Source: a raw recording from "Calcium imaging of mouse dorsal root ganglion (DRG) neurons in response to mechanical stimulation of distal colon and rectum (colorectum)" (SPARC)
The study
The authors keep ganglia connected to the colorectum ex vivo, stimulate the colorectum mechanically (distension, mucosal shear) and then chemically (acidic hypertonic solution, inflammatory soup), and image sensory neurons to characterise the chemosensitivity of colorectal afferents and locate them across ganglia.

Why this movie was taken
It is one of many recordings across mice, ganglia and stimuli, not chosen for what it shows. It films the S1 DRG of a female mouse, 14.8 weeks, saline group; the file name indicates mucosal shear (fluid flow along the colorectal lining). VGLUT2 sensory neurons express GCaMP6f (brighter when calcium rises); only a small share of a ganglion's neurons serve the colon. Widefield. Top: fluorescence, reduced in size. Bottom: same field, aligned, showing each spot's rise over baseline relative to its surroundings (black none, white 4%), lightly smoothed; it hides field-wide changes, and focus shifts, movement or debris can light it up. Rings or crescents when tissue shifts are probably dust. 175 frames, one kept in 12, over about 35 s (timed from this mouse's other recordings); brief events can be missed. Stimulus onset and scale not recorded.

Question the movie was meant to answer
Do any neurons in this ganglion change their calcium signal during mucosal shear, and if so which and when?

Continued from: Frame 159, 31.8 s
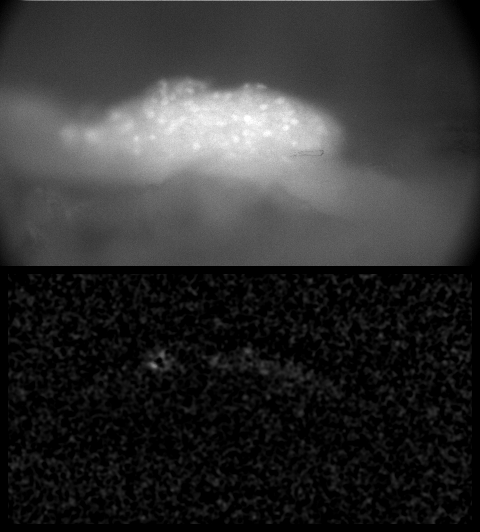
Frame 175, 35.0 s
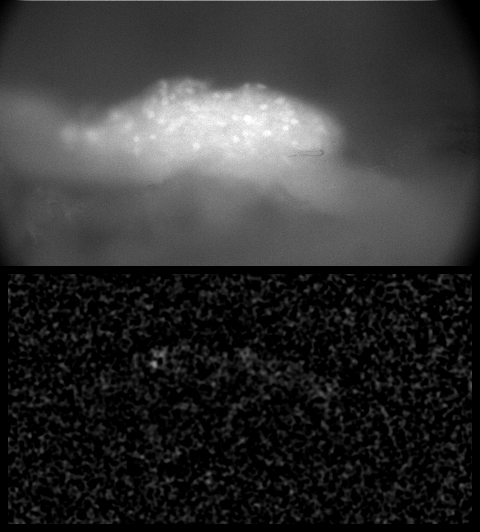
The ganglion probably stays in its shifted position or focus to the end of the recording, with no neuron showing a convincing new calcium rise. The upper haze persists from 31.8 to 34.4 s and the shoulder signal remains broken specks around a dark centre, so lasting displacement still fits better than shared firing. Both look fainter at 35.0 s, but grain strengthens inside and outside the ganglion in that frame, so this need not mean calcium is clearing. A faint spot near the lower margin comes and goes from 31.8 to 34.4 s; a nearby soma could be firing weakly, but it borders the dark debris, making movement at least as likely.

Across the movie, the best candidate is the second neuron, active from about 4.6 to 18 s, weakly raised to about 21 s, and strong again from 23.5 to 25 s. The middle neuron, from about 22 to 24.5 s, is a weaker candidate. Both were active only while the ganglion jittered, from 3.4 to 25.7 s, which would fit shear if the flow caused the jitter. Without a stimulus mark that link is inferred.

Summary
In the S1 ganglion, sensory neuron somata take up calcium when spikes from their peripheral endings invade them. GCaMP6f reports that entry until pumps and buffers clear it. Most visible neurons showed no clear change for 35 s. One neuron in the ganglion body was very probably active: its rise began at about 4.6 s, reached 4 to 5%, waxed and waned to 17.9 s, and fell to about 1% by 18.7 s. It stayed weakly raised, with small renewals to about 21 s. The same cell then rose strongly again from 23.5 to 25 s and cleared by about 25.9 s. A separate mid-ganglion neuron, about four soma widths away, rose from about 22.1 s, peaked at about 2% near 23.2 s and faded by about 24.5 s. The shoulder signal switched between two positions with the tissue's movement, so it is probably dust or moving tissue. The ganglion was still until 3.2 s, jittered from 3.4 to 25.7 s, and then lay still in a slightly changed position; a sharp defocus came at 18.3 s.

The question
Mostly yes. One neuron in the ganglion body changed its calcium from about 4.6 to 21 s and again from 23.5 to 25 s; a mid-ganglion neuron probably did so from about 22 to 24.5 s. Both rises stayed round and fixed, and neither followed the tissue displacement, so movement is an unlikely source. No stimulus mark exists, but both cells were active only within the 22 s of jitter. A shear recording from another mouse also shows its ganglion displaced for about 22 s, so the jitter may mark the flow. If so, the body neuron began about 1 s after onset and cleared as the flow ended. In this ganglion's probable distension recording neither cell rose, although another cell did. Shear without distension responses is the profile called mucosal, about a fifth of S1 colorectal afferents in earlier work (PMC6513768). One trial of each stimulus cannot exclude spontaneous firing, and deep or brief responses could be missed.

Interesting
1. The body neuron's signal spanned about 21 s with uneven strength, near silence around 22 s and a strong late return. This could be irregular or bursting discharge under steady flow, instead of simple adaptation. I have high confidence that it is calcium and low confidence in the firing pattern. Repeated, marked shear trials at full frame rate, with recordings from single afferent fibres, would test it.

2. Both neurons were active only while the ganglion jittered. The flow may drive endings in the mucosa, or traction on the nerve may itself excite the axon or soma. My confidence favours the mucosa only moderately, since distension also moved this ganglion without exciting either cell. Gently pulling the nerve without flow, and running flow with mucosal endings anaesthetised, would separate these.

3. The mid-ganglion neuron peaked just before the body neuron's late return. They could share a change in the flow or gut wall, or it could be coincidence. Coupling through satellite glia is less likely here: neurons in 3-month-old mice showed no dye coupling to neighbouring cells' glia, unlike older mice (PMC9916822). My confidence in any link is very low. Repeated trials, with both cells traced from the colorectum, would show whether the order recurs.

